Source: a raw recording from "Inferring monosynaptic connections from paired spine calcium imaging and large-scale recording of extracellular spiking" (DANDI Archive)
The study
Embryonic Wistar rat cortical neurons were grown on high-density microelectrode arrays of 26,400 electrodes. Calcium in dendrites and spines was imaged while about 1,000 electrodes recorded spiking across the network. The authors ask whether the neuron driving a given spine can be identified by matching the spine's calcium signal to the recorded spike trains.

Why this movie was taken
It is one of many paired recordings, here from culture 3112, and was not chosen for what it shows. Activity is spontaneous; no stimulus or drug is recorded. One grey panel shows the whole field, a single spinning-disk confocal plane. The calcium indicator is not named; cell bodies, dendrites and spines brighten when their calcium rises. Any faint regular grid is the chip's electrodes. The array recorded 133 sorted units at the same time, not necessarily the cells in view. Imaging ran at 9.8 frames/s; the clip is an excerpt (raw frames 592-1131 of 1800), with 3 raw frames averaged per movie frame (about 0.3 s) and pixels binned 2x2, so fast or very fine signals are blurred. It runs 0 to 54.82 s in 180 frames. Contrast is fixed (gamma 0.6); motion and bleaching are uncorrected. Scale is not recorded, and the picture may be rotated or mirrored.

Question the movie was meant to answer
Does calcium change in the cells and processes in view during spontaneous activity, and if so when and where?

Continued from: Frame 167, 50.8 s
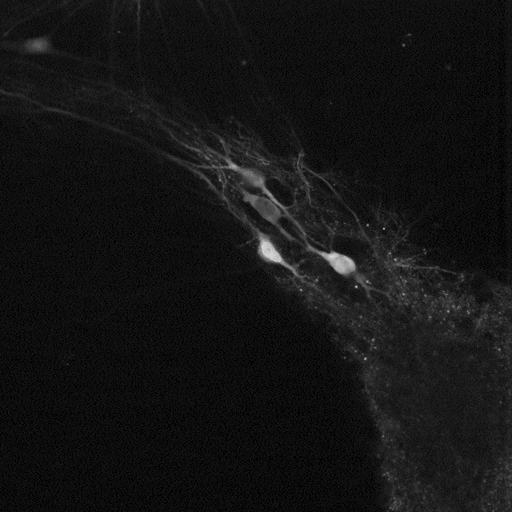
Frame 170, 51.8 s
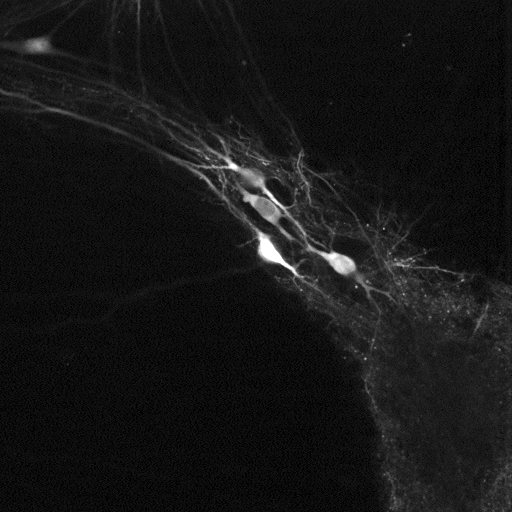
The network has fired an eleventh shared burst, about 5 s after the tenth, a gap in the middle of the 3 to 8 s range and consistent with variable ignition. By 51.1 s calcium has risen in the somata, thick dendrites, fine neurites, neurites fanning across the chip and the blurred cell, which supports that cell's membership in the network. The fine neurites and the outer neuron's dendrite had already begun to brighten at 50.8 s, before the upper soma and the one nearer the mass moved, so this burst starts in the same order as the tenth.

Fine neurites and the outer bright neuron's forked axon dim by 51.5-51.8 s, while that soma and its dendrite bases stay saturated. In the dimmer neuron with the visible nucleus, the cytoplasmic rim falls but the nuclear region stays brighter than before the burst, narrowing the contrast. Calcium may be equilibrating into the nucleus, though out-of-focus cytoplasm could contribute.

The mass-edge process lights continuously from a branch of the neuron nearer the mass, again supporting its assignment to that cell.

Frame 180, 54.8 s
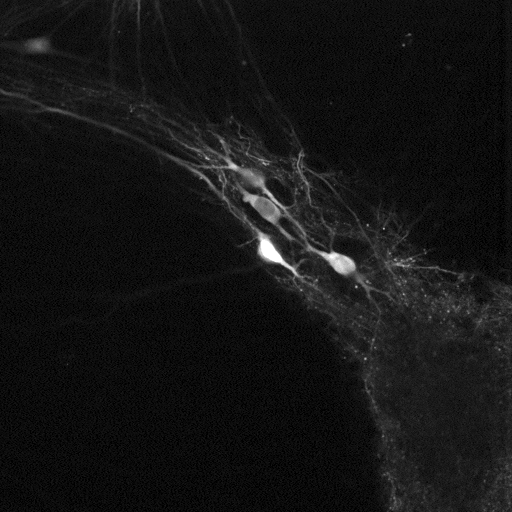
The neurons first clear the eleventh burst's calcium, then fire a twelfth, smaller shared burst about 3 s after that one. The outer bright neuron leaves saturation by about 53.3-53.6 s, and thick dendrites fade to about 53.9 s. At 54.2 s fine neurites in the bundle, the outer neuron and its small branches brighten first. By 54.5 s every cell has risen: the outer soma is saturated with its axon lit across the chip, the neuron with the visible nucleus more than doubles in its cytoplasm, and the upper soma gains about a third and the one nearer the mass about a sixth. The mass-edge process and the neurites fanning across the chip light too. The blurred cell and the short process in the mass join only weakly. By 54.8 s the signal is already falling in all of these except the outer soma, which saturation hides, so the burst's peak lies within the recording.

The array counted 816 spikes, about half as many as in most broad bursts, and the calcium rise is about half as large. The short recovery since the eleventh burst could explain this.

Recruitment therefore seems graded: eleven broad bursts, this reduced one, and a few partial or local events that should be the most useful for matching spikes to calcium.

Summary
Cortical neurons joined by bundled neurites probably excite one another until activity spreads through the network. Spikes and synaptic input then raise calcium, and pumps and exchangers clear it. The cells in view shared twelve calcium events: eleven broad ones near 0.8, 7, 15, 20, 25.3, 28, 34, 38, 41.7, 46 and 51 s, and a reduced one at 54.3 s that peaked at 54.5 s and was already falling at 54.8 s. Gaps of about 3 to 8 s fit variable ignition better than a fixed clock.

Fine neurites rose and cleared fastest, while the somata and thick dendrites rose a little later and stayed raised for seconds. The soma nearer the mass rose by about 15-60% over a high baseline and cleared slowest, probably because it holds much indicator. Smaller events included a beaded, axon-like fibre from 9.2 s to about 13 s, a brief rise almost confined to the blurred cell at 11.6 s, and a partial network event near 23 s carried in view mainly by the outer bright neuron.

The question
Yes, calcium changes repeatedly in the somata, thick dendrites, fine neurites and probable axons in view. The movie answers this clearly for the larger structures: the quiet frame at 14.7 s contrasts with the bursts at 15.3, 29.1 and 43.5 s, the field barely moves, and isolated puncta stay nearly steady, so drift or bleaching cannot explain the rises. Each shared event coincides with a peak of network firing on the array, and the smallest spike peaks, 516 near 23 s and 816 at 54.3 s, gave the smallest calcium rises.

For spines the answer is only partial. Some puncta in the mass brightened with bursts, but none could be identified as a spine with its own transient, and averaging hides which cell led. Saturation hides the outer neuron's peaks. Without spike trains unit by unit, the movie cannot show which neuron drove any signal.

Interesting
1. Fine neurites ran ahead of the slower somata in most bursts: at 15.0 s they had made about 80% of their rise and those somata less than half, and at 45.9, 50.8 and 54.2 s they turned up first, together with the outer neuron. Thin processes may gain calcium faster for their volume, or synaptic input or axonal spiking may come first. I am fairly sure of the order, unsure of the cause. Faster imaging aligned to array spikes, with glutamate receptor blockers, would help separate these.

2. The outer neuron responded strongly in the partial event near 23 s, when its neighbours' somata barely rose and the array saw about a third of a large burst's spikes. It then joined the burst at 25.3 s and was first to turn up before later ones. It may be unusually excitable or connected to an early-firing subgroup. Matching the cell to a unit, patching it and blocking synapses would test this.

3. In the dimmer neuron with a visible nucleus, cytoplasmic signal roughly quadrupled in large bursts while the nuclear region roughly tripled and fell more slowly. The nuclear-to-cytoplasmic ratio dropped from about 0.65 to 0.45-0.5 and recovered within about 2 s. Nuclear calcium may therefore lag and smooth each burst rather than ignore it, which could matter for activity-dependent transcription. I am moderately sure, because indicator exclusion from the nucleus or out-of-focus cytoplasm could mimic it. A nucleus-targeted indicator with confocal stacks would decide.

